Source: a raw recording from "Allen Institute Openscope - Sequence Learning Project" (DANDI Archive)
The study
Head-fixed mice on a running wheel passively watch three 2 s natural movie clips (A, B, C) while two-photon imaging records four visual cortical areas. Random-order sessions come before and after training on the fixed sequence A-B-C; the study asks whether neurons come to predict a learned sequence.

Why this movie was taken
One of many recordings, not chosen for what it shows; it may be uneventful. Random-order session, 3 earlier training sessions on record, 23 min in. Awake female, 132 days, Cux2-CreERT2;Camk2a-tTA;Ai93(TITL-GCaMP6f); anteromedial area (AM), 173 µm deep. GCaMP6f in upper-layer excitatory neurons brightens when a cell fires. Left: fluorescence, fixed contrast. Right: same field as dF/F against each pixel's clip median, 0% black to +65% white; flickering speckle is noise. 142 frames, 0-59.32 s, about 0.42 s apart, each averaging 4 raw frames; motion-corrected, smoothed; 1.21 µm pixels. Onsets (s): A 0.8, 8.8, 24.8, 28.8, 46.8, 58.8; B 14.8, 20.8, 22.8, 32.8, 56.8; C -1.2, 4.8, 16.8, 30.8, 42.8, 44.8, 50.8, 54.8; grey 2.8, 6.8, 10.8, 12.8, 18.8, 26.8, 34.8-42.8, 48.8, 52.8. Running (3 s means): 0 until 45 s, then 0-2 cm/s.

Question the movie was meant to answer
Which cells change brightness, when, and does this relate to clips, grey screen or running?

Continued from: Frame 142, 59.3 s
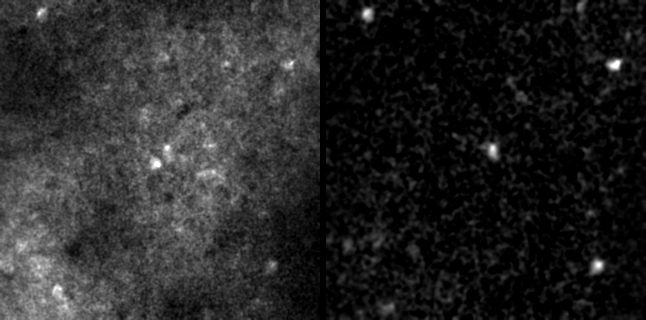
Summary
AM's upper-layer excitatory neurons fire sparsely, with activity passing between small, changing groups of cells. Spiking admits calcium, GCaMP6f brightens, and many somata lose over half their signal within one 0.42 s frame of their peak; longer plateaus imply continued firing. Against this changing background one cell is regular: a soma at an upper corner saturates in every complete presentation of A, about 0.7-1.3 s into the clip. Strong activity also occurs without a moving image: two neighbouring somata fire in grey at 12.2 s, a neuron with bright dendrites at 20.2 s, and three bodies at 42.5 s.

The branching neuron beside the pale somata bursts repeatedly, at 16.4, 30.3, 33.2-34.5 and 46.3 s, with calcium filling dendrites over 100 µm or more. Its branches vanish in one frame while the soma persists (30.7, 34.5, 46.7 s). Another neuron, below the compact bright cell, fills its dendrites once, at 23.6 s in B.

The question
Mostly yes for one cell, no for most. The upper-corner cell saturates in all five complete As (peaks at 1.7, 9.7, 25.7, 29.9 and 47.5 s) and reaches saturation in no C, B or grey; shuffling the clip labels over all active sites makes this very unlikely by chance (p < 0.001). It is not exclusive: it brightens moderately as some Bs end (16.8, 24.7 s), and it rises early around the last A (58.5-58.9 s). A weak body at the upper edge follows the same As. Four of the five A responses came at rest, so running is not needed.

No other cell is this reliable. The branching neuron bursts in B, A and C at different phases; its four strong bursts all fall within clips, which is suggestive but too few to test. A cell across the field fires 0.3-0.5 s into three of seven Cs, but also in grey. Two or more small bodies near the opposite corner fire in some As and in grey. Strong bursts before 45 s did not need running; running later was slow and brief (about 45-51 s and after 57 s) and overlaps clips. One minute in random order cannot test learned prediction.

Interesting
1. The corner cell's fixed lag suggests that it responds to content about a second into A rather than to the clip's onset. Its weaker firing at three of the five B endings (16.8, 24.7, 58.5 s) could be a response to a similar feature late in B. It is not what learning A-B-C would predict, since there A follows C. I am confident of the A preference within this minute, but not of its cause. All presentations in the session, and clips cut or shifted in time, would test it.

2. The branching neuron's dendrites load widely, then darken before its soma. This could reflect back-propagating spikes, local dendritic spikes and fast clearance in thin branches. Static structures elsewhere do not change with the bursts, so a large focal shift is unlikely, though a very small one is not excluded. Faster multi-plane imaging with a static red marker would settle the cause.

3. The soma beside the vessel-like profile stays near the ceiling from 50.1 s, before C, to 53.0 s, just after it. Such a plateau implies repeated firing, perhaps spontaneous activity prolonged by visual input. My confidence is low, because at 55.1 s its rise followed C onset and it also fired in grey and late B. Many repeats with varied grey durations would test whether pre-clip firing predicts the response.

4. The compact central cell and its dendrites stay bright with almost no dF/F change, and its nucleus is not dark. It may be a nuclear-filled, high-expressing cell; such GCaMP6 cells are reported to respond weakly (PMC4846379). High resting calcium is the alternative. A z-stack with a nuclear label, plus lifetime imaging of a suitable calcium sensor, could distinguish these.

